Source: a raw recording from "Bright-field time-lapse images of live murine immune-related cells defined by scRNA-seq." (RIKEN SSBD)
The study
Single live mouse cells were filmed, then isolated by an automated cell picker and profiled by single-cell RNA sequencing, which gave each cell its type. One set covers three cell lines (T cell, leukemia, hematopoietic progenitor); another covers primary blood CD4+ T, CD8+ T and B cells.

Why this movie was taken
It is one of many recordings in a collection pairing label-free movies with sequencing-defined types, and was not chosen for an event. This cell was typed as the leukemia line; the lines were imaged as a mixture (inferred from the file name). Bright field, Nikon Ti2-E, 20x objective, one focal plane; grey levels are optical contrast and depend on focus, with no reporter. 30 frames, 1 min apart, 0 to 29 min. The field is a 32 x 32 µm crop, enlarged 4x to 0.08 µm per pixel, so fine detail is limited; contrast is fixed and no frames were dropped or averaged. The crop appears re-centred on the cell (inferred), so travel cannot be read. No treatment is recorded; medium, temperature and substrate are unknown.

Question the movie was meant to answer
No specific question is recorded; what can be seen of this cell's shape, outline and internal texture over 29 min, and does any of it change?

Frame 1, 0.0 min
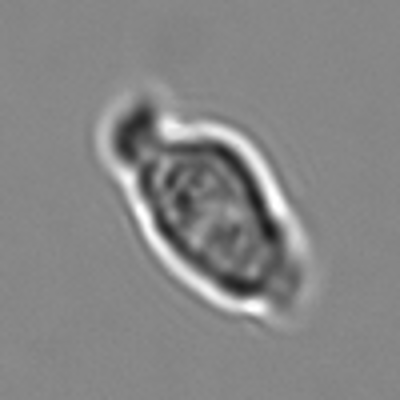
This is a single mouse leukemia-line cell, a blood-lineage cell whose shape is set mainly by the actin cortex beneath its membrane. In related white blood cells, myosin II contracts that cortex while actin polymerization pushes out a front, and a polarized cell often carries a contractile tail, the uropod. Without a label, contrast comes from refractive index and focus, so nucleus, mitochondria and granules cannot be told apart with certainty. The recording asks how much shape and texture alone reveal about a cell whose identity was later read from its RNA, and whether either changes in half an hour.

The cell is already polarized rather than resting as a sphere: its body is an elongated oval about 9 µm across, and the whole cell spans about 21 µm. One end carries a dense knob set off by a narrow neck, which could be a uropod, a bleb or a blunt pseudopod. The opposite end extends a paler, low-contrast lobe, probably thinner cytoplasm and possibly a leading edge. A single frame cannot say which end leads. The continuous, sharp outline and granular interior suggest an intact cell, with the darkest inclusions gathered in the half nearer the knob. Nothing here indicates division or death.

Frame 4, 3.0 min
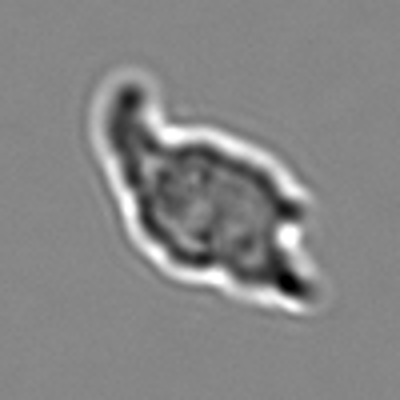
The cell is actively remodelling both ends, but in different ways. The knob persists in every frame and lengthens from roughly 4 to 6 µm into a finger tapering out of the body, its neck no longer pinched. A simple bleb usually rounds up and retracts within a minute or two (PMC4632591), so this persistence favours a uropod, though a slender pseudopod remains possible. Its rim is softer than that of the equally thin points at the other end, so it probably lies off the focal plane, and nothing here shows whether its tip adheres.

The opposite end changes each minute: its pale lobe shrinks by 1 min, a dense ridge extends along one flank at 2 min, and by 3 min two dense points flank a notch. Such turnover suggests competing actin-driven protrusions at a probable front; the bright spot in the notch is probably light focused by the concave margin, not an organelle. A new indentation along one flank could reflect local cortical contraction. The inclusions rearrange too much between frames to follow individually, partly through changes in shape and focus.

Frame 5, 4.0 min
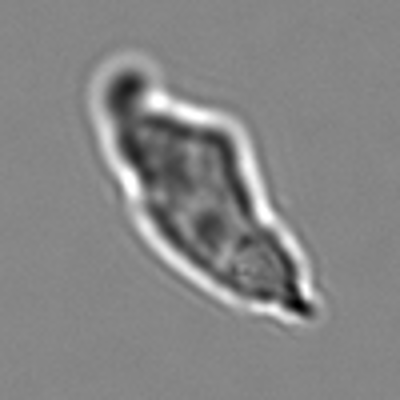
The cell has drawn itself into a narrower, longer spindle, pointing to cortical tension along its flanks together with pulling or extension at its ends. It now spans about 24 µm, up from roughly 22, while the mid-body has thinned from about 10 µm to 6–8 µm, so the cytoplasm is probably redistributed rather than added.

At the notched end, one dense point has gone and the notch has closed, leaving a single sharp tip. The lost point may have retracted or merged with its neighbour. The earlier indentation has smoothed out, and a shallow waist has appeared on the opposite flank, so any constriction there is local and short-lived.

The knob persists, but its free part is shorter because the body has broadened into its base. This weakens my earlier choice of the notched end as the front: a tapered tip with the body filling toward the knob would also fit a trailing, adherent tail. Polarity remains open, since re-centring hides travel.

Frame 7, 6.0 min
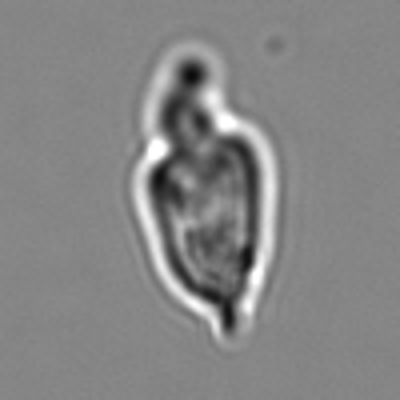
The cell has swapped its spindle shape for a teardrop body with a separate finger, so the tightest constriction now lies at the finger's base. It shortens quickly from about 24 to 21 µm by 5 min while the sharp tip blunts, as if that end partly let go or was pulled in. By 6 min a thin spike about 2–3 µm long stands there, either a new protrusion or a retraction fibre.

The knob end has regained its free length, reaching 6–7 µm. An indentation on one flank at 5 min is matched by one on the other at 6 min, forming a neck, probably from local actomyosin contraction. Behind the dense tip the finger now shows internal texture, suggesting that cytoplasm fills it. This fits an organelle-bearing uropod but does not exclude a filled pseudopod.

The body, bent relative to the finger at 5 min, lines up with it a minute later, so it is probably only loosely attached. Polarity remains unresolved.

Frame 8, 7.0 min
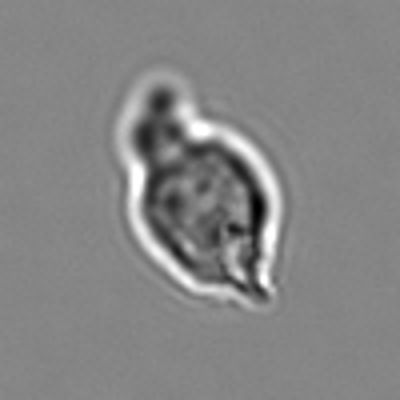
The cell is contracting along its length and rounding its body, probably as cortical tension draws in both ends. Overall length falls from about 22 to 19 µm in a minute, while the body widens slightly, from about 8.5 to 9 µm, so cytoplasm appears to be moving back into the middle.

The finger shortens by about 1 µm and its neck softens along one flank, yet its dense tip and the two dense spots behind it keep their arrangement. The finger therefore seems to move as one unit, a little more in favour of a stable uropod-like structure than a freshly built pseudopod. Its paler tip may only reflect focus.

At the opposite end, the thin spike gives way to a broader-based point where two dense ridges converge around a bright strip. This could be a folded membrane, a ruffle, or a stretched attachment; its persistence as a point despite shortening hints at adhesion. Which end leads is still unclear.

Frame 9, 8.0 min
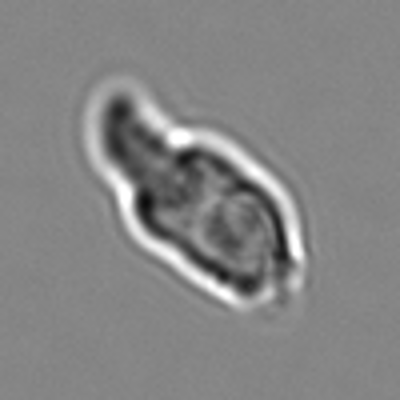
The cell is stretching out again, so the contraction at 7 min was brief. Its well-defined outline lengthens from about 19 to nearly 21 µm as the body narrows from about 9 to 8 µm, and the axis turns only about 15–20°.

The opposite end has lost its point and is now blunt, with a faint, low-contrast lobe at one corner where the dense border is interrupted. The lobe may be a thin new protrusion or a small bleb, like the pale lobe at the start. The point was therefore not a lasting anchor, and this renewed turnover modestly favours that end as the front.

The finger regains about 1 µm and its base widens, probably letting cytoplasm pass. Its dense spots have become streaks, so my reading of it as a rigid unit was too strong.

Toward the blunt end, a rounded area about 5 µm across emerges. It could be the nucleus, which in migrating T cells lies ahead of the uropod and its microtubule-organizing centre (PMC2808253), but focus or a vacuole could also explain it.

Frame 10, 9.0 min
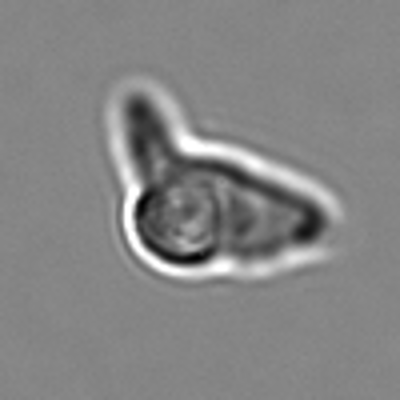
The cell has bent sharply and divided its contents between a rounded body and a tapering extension, a shape that could accompany a turn. The finger and extension now meet at roughly 110°, instead of lying nearly in line. The extension reaches about 9 µm beyond the body and ends in a dense tip with an open, weakly defined margin, where the cell was blunt a minute ago. Actin-driven protrusion, or cytoplasm pushed forward by cortical contraction, could do this; the renewed growth modestly favours this end as the front. The finger persists at about 7 µm but has narrowed.

At the bend, a round, textured compartment about 7 µm across shows a strong outer rim and a curved inner boundary. It could be the nucleus, or thick cytoplasm gathered behind a local constriction or fold. It lies near the finger's base, so it cannot be matched confidently to the area seen at 8 min, which weakens my suggestion that the latter was the nucleus.

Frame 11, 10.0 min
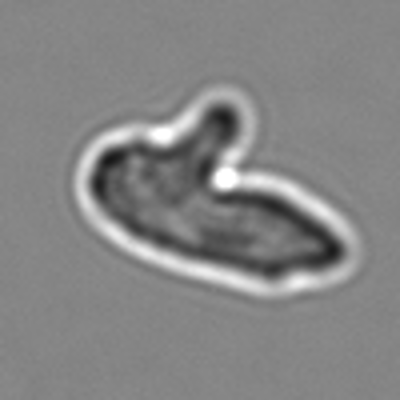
The cell has realigned its main body and turned the finger into a side arm, either beginning to repolarize or ballooning at its bend for a moment. A broad, rounded lobe now reaches about 8 µm past the finger's base, and the body runs about 21 µm from this lobe to the tapered tip. The former bend probably swelled into the lobe as cortical pressure pushed cytoplasm there or actin extended the edge. The cell's projected area also rises by about a quarter, from roughly 118 to 146 µm², so it has probably flattened or spread as well as moved its contents. Its border is dense all round, with no faint, open front.

If the side arm is the old finger, it has shortened from about 7 to 5 µm and swung closer to the tapered extension, leaving a deep cleft. Local actomyosin contraction could produce that fold. With only one frame per minute, the old finger could instead have become part of the lobe and the arm be new. A mid-flank position weakens the uropod reading and the case for the tapered end as sole front.

The round compartment and its inner boundary have gone, so that boundary was probably a transient fold or constriction, although a nucleus could have deformed or shifted out of focus.

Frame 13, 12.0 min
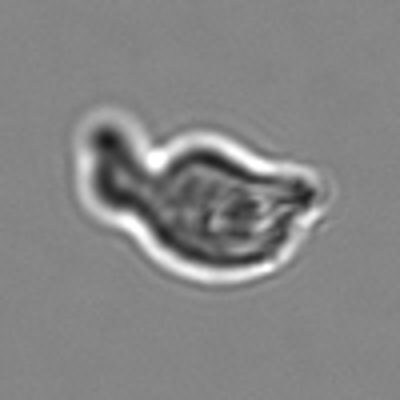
The cell has emptied the rounded lobe back into its main body and returned the side arm to one end, so the lobe was temporary. By 11 min the lobe merges smoothly into the arm's base. By 12 min only an elbow about 3–4 µm wide remains, while the body has widened from about 6 to 9 µm. Cytoplasm probably flowed through the narrowing neck as the cortex contracted behind it. The projected area falls by about a sixth between 11 and 12 min, back to about 117 µm², so the body has probably thickened too. The arm's dense tip and adjoining cleft can be followed throughout, which favours one persistent, uropod-like tail over repolarization.

The opposite end remodels faster: its taper becomes a square edge about 6 µm wide at 11 min, then a point with converging ridges and a faint fringe beyond it. Ruffling or folding of a thin actin-rich front would fit, as would membrane wrinkling during retraction. The sharper internal streaks may partly reflect focus, so they cannot be assigned to organelles.

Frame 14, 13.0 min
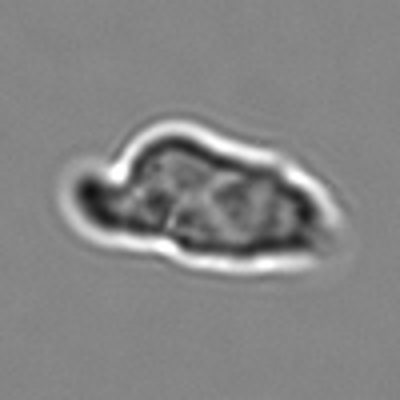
The cell brings its tail into line with its body while opening up the opposite end, moving toward a straight tail–body–front layout. The elbow straightens so that the dense tip lies close to the body axis, and beside the cleft the body forms a rounded shoulder over the arm's base. The arm's free part measures only about 3 µm from the cleft but 7–8 µm along the opposite flank, and the cell as a whole does not shorten, staying near 20 µm. Folding of the base against the swollen shoulder therefore explains the shorter look better than retraction or absorption of the tail.

The pointed end has broadened, and its dense border is now interrupted by a gap about 3 µm wide with a faint fringe beyond it. This low-contrast edge resembles those at 0 and 8 min and modestly favours a thin, recurring front over retraction wrinkles, although a small bleb remains possible.

The sharp streaks have given way to rounded areas separated by paler bands, too different to match. A thin line meets a small flank indentation, perhaps a membrane fold.

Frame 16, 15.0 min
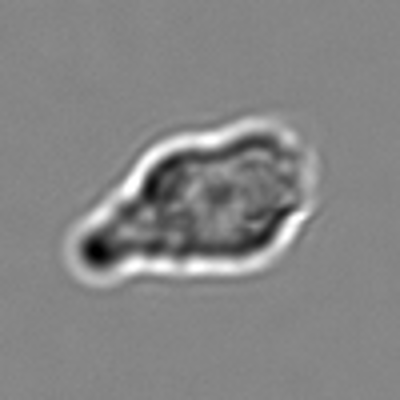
The cell has straightened into a tail-and-body form with a broad opposite end, the clearest front–rear layout so far. By 14 min the cleft beside the tail has opened and a free tail 5–6 µm long lies along the body axis, which confirms that its base had only been folded. The small flank indentation deepens into the neck at 14 min, consistent with local cortical constriction, then smooths by 15 min as the tail's base widens into a cone, probably filled by cytoplasm. Its dense tip becomes a compact knob about 2 µm across, which fits a contracted uropod, although focus could add to the density.

The other end puts out a faint nodule at 14 min, perhaps a small bleb or protrusion, which is no longer distinct by 15 min. A weakly bordered, uneven edge about 6 µm wide now spans that end, modestly favouring a thin, actin-rich front. Overall length stays near 18–19 µm, so this is mainly reshaping, and the axis turns about 30° over the two minutes. A dark spot in the paler mid-body could be a nucleolus, but one frame cannot establish that.

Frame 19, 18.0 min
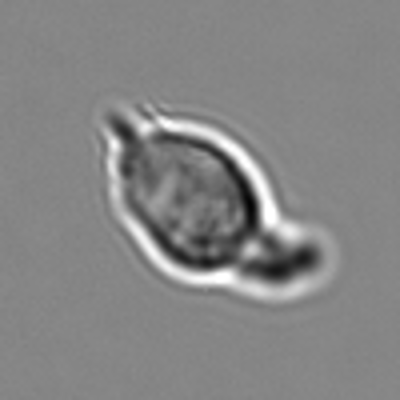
The cell runs through a quick protrusion cycle at its broad end while its axis swings round. At 16 min that edge breaks into a beaded fringe, probably actin-driven ruffles or small blebs, as a neck tightens at the tail's base. By 17 min a smooth, pale cap about 4 µm deep lies ahead of the granular body. A lamella whose actin meshwork excludes organelles would look like this, as would a broad bleb; either strengthens the case for this end as the front. The cap is gone by 18 min, leaving a spike 2–3 µm long near the earlier corner nodule, perhaps a retraction fibre or new protrusion.

If the dense-tipped tail is the same one, the axis turns about 120° in the same sense over two minutes, suggesting steering by the front or pivoting on weak attachments. The tail lengthens, then bends beyond a tight neck, while the body rounds into an oval, consistent with cortical contraction. The dark spot from 15 min cannot be followed, so my nucleolus suggestion gains no support.

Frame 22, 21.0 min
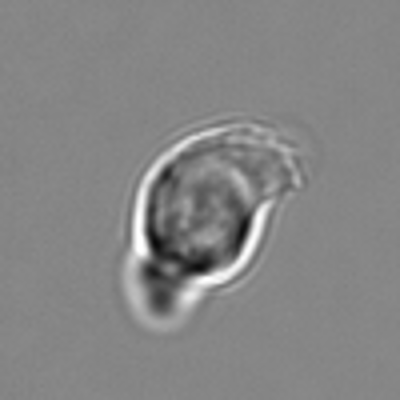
The cell rebuilds its front and ends with its broadest thin protrusion so far, while the tail persists. At 19 min the body stretches and a pale lobe fills in beside the spike. By 20 min the spike is no longer distinct, probably absorbed or retracted, and a beaded, weakly bordered edge caps a shorter, rounder body. By 21 min a curved flap extends about 4 µm beyond the granular body. Its fine ridges and faint rim fit an actin-rich, ruffling lamella better than a smooth bleb, strengthening this end as the front.

Between 20 and 21 min, flap and tail turn together by roughly 70–80°, opposite in sense to the swing from 16 to 18 min. The whole axis probably pivots on weak attachments, and the reversal argues against passive spinning in a steady flow. A small bright spot stays at the tail's neck throughout, supporting its identity, though it may be light focused by the constriction. The tail shortens and its bend is lost, consistent with uropod contraction.

A bright arc now separates flap from rounded body; it could be the nucleus's front margin, or simply where thick cytoplasm thins.

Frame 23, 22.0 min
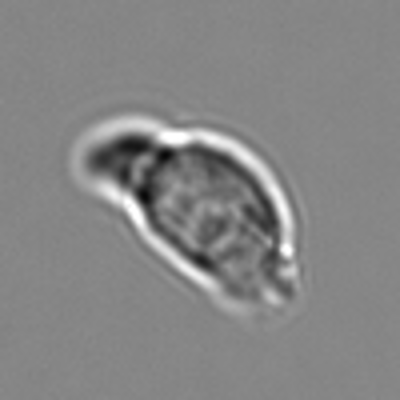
The cell collapses its broad front flap and stretches into a tail-to-front oval, again cycling its front quickly while keeping the tail. The flap's place is taken by a weakly bordered edge about 6 µm wide, with a small beaded nodule at one corner. Loss within a minute fits a thin lamella that folded back or retracted; fine streaks just behind the edge could be folded membrane. The overall span increases from about 16 to 20 µm.

The tail, recognizable by its dense contents and the bright mark at its neck, lengthens from about 3–4 to 5 µm as its base widens, suggesting the neck relaxed and let cytoplasm in. The mark has spread from a spot into an arc, so it probably reflects the changing neck shape rather than a fixed organelle.

Tail and front swing together by roughly 90°, in the same sense as a minute earlier, further supporting whole-axis pivoting on weak attachments. The bright arc behind the former flap has gone, which weakens the idea that it marked the nucleus.

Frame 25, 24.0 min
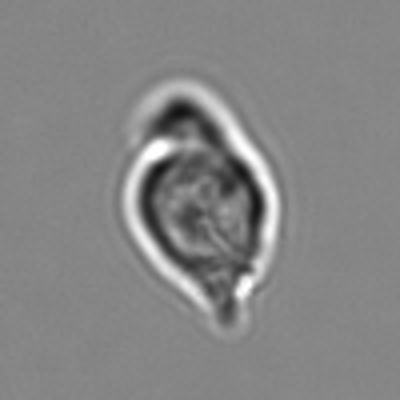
The cell withdraws its front and rounds up, while the tail shortens and fills at its base. At 23 min the body tapers toward a pale front edge with a small spike at one corner. By 24 min that edge has narrowed to a blunt tip about 2 µm wide, and the body behind it has swollen to about 10 µm, probably as cortical contraction returned cytoplasm to the middle.

A thin line about 5 µm long runs inward from a notch beside this tip. It resembles the line at 13 min and is probably a membrane fold left by the collapsing front, though a cytoskeletal bundle is possible.

The tail hooks toward one flank at 23 min, then becomes a broad, dense cone about 4 µm long with a cleft on that side. The bright arc at its base joins the flank's outline, so it fits a fold better than a nuclear margin. The axis turns only about 20° per minute, in one sense, more slowly than the earlier swings.

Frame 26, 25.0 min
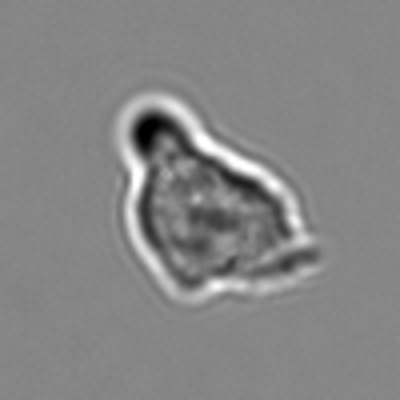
The cell reopens its front as a broad, asymmetric edge while the tail re-forms a knob, so the rounding at 24 min was another brief contraction. The blunt tip is replaced by a front about 10 µm wide. A dense ridge, roughly 6 µm long and 1–1.5 µm thick, runs along one side and projects 2–3 µm beyond the body. It could be an actin-rich ruffle or folded lamella seen edge-on, or the old tip swung sideways; a retraction fibre would usually be thinner. The thin line beside the old tip is gone, which fits a transient membrane fold better than a stable bundle.

The tail's cleft opens into a shallow neck and the bright arc at its base vanishes, supporting the fold reading. The knob's tip is very dense, consistent with a compact, contracted uropod, though thickness or focus could add to this. The tail–body axis turns about 25°, again a modest pivot. The interior shows only diffuse patches, with no traceable nucleus.

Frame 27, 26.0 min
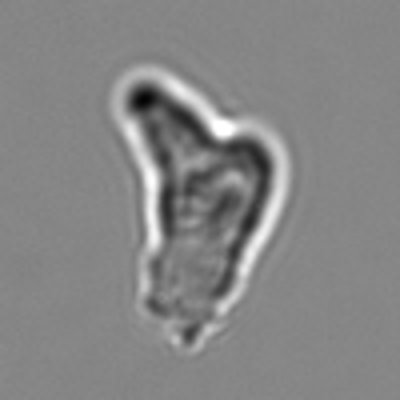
The cell stretches out from its compact form and extends its front again, with contents and thin cytoplasm now clearly segregated along its axis. Overall length rises from roughly 17 to 21 µm. Ahead of the textured body lies a smoother, paler zone about 6 µm long and wide, ending in a ragged edge with a small dense nodule. An actin-rich lamella that excludes organelles would look like this, strengthening this end as the front; the nodule could be a small bleb, ruffle or retraction remnant. The dense side ridge is gone, so it was another short-lived fold or protrusion.

The tail lengthens into a cone with a dense tip, while a cleft on one flank sets it off from a bulging shoulder. Local cortical contraction could produce both, and the bright spot in the cleft is probably focused light. Curved bands inside the shoulder could be a deformed nucleus or membrane folds; nothing at 25 min can be matched to them. The axis turns only about 15–25°, another modest pivot.

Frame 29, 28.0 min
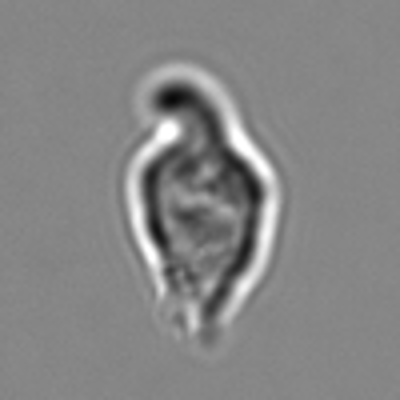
The cell cycles its front again while a ring-like constriction at the tail's base forms and then relaxes on one side. By 27 min the smooth, organelle-poor zone has become a textured front about 9 µm wide, with a rounded lobe on one side and a frayed, faint edge on the other. Cytoplasm probably flowed forward into the thin protrusion. By 28 min that front has narrowed to a dense prong beside a beaded fringe, split by a bright gap. Folding of a collapsing lamella or two competing protrusions could produce this.

The single cleft at 26 min becomes a two-sided neck, isolating a tail 6–7 µm long, consistent with local actomyosin contraction. The original cleft then smooths, leaving the opposite one, and the tail hooks sharply to that side, so the bend probably accompanies uneven tension. Its dense tip persists, favouring the uropod reading. The axis swings only about 15–20° and returns, unlike the earlier large pivots. The curved bands from 26 min cannot be followed, so they do not help locate the nucleus.

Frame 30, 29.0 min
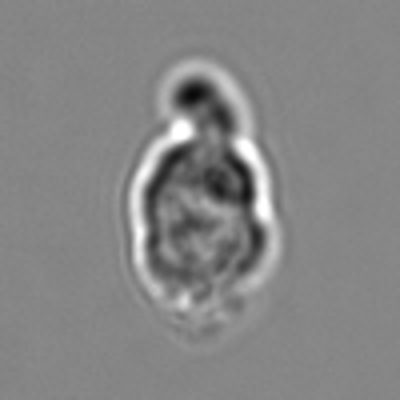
The cell resolves its split front into a single broad protrusion and ends the recording still polarized and remodelling. The prong and gap have given way to a faint, beaded fan about 3–4 µm deep, and the body just behind it widens from about 6 to 8 µm. Cytoplasm probably moved forward as thin actin-rich membrane spread, though small blebs could contribute to the beading.

The second cleft returns at the tail's base, restoring a two-sided neck about 3 µm wide, while the dense tip unhooks partway toward the axis. A new shallow waist on one flank suggests local cortical tension there too.

A pale band across mid-body and a dark patch ahead of it roughly keep their arrangement from 28 min. They might mark the nucleus and its dense contents, but one minute's persistence is weak evidence. The dense ring-like area by the rear shoulder is newly distinct and could be organelles or a fold.

Over 29 min, the lasting feature is the probable uropod; front, outline and texture keep changing, without visible division or death.

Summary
This leukemia-line cell stays polarized for most or all of the 29 min. Probably, actin polymerization extends one end while actomyosin contraction shapes the body and the dense-tipped tail, as in other migrating white blood cells. A knob is present at 0 min and lengthens into a finger by 3 min, and the cell stretches to about 24 µm at 4 min. The cell bends sharply at 9 min and swells a side lobe at 10 min, when its projected area rises by about a quarter; the lobe empties and the area returns by 12 min. A clear tail–body–front layout follows at 15 min. The opposite end then makes and loses pale, thin protrusions within a minute or two, notably at 17, 21 and 26 min. The cell rounds briefly at 24 min, then re-extends and ends with a beaded fan and a necked tail at 29 min. The tail–front axis turns by roughly 200° in one sense from 11 to 18 min, then by about 220° back from 19 to 24 min, and only modestly afterwards. The early choice of front was uncertain; repeated thin protrusions later favoured the end opposite the tail, but re-centring hides travel.

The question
The movie answers the descriptive question clearly for shape and outline, and only partly for internal texture. The cell alternates between elongated and compact forms: an oval with a knob at 0 min, a long-fingered cell at 8 min, a shouldered body at 13 min, a rounded form at 24 min and a necked one at 29 min. Its border is mostly sharp but becomes faint and interrupted at the probable front (for example at 0, 8, 13, 16, 20 and 29 min). The interior stays granular while its pattern changes, and no nucleus or organelle can be followed, partly because focus and cell thickness alter contrast. No division or death is visible. One cell cannot show whether these traits distinguish leukemia cells, and three other recordings of the same type differ widely: one cell has a similar tail and cycling pale front, one stays mostly round with brief protrusions, and one is much larger and spread.

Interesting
1. The tail outlasts every front protrusion, although its identity is least certain at 10 min. It could be a stable uropod that preserves polarity while the front explores; in neutrophil-like cells, the rear of a strongly polarized cell resists new inputs (PMC8595366). Its rim is softer than the body's in every frame, so it often may lie off the focal plane, perhaps raised from the surface. I am moderately confident that it is a uropod. Labelling F-actin, myosin II and a uropod marker such as CD44 or phosphorylated ERM, with z-stacks and uncropped tracking, would test its identity, height and the direction of travel.

2. The whole axis swings by roughly 60–90° per minute at 16–18 and 20–22 min, in opposite senses. The reversal makes passive spinning in a steady flow unlikely. Steering by the front or pivoting on weak adhesions could explain it, but changing flow or a rapid swap of ends would look similar at one frame per minute. The tailed cell of the same type keeps its axis within about 50° over its recording, so such swings do not simply come with this shape. I am fairly sure the orientation changes and unsure why. Imaging every few seconds on adhesive and non-adhesive surfaces, with flow controlled, would separate these.

3. A neck repeatedly forms and relaxes at the tail's base (6, 14, 16, 27, 29 min), and thin internal lines appear at 13 and 24 min. Local contraction may gate cytoplasm between tail and body, while the lines may be membrane folds. I am moderately confident about the neck and less so about the lines. Myosin inhibition and a membrane dye with z-stacks would test them.

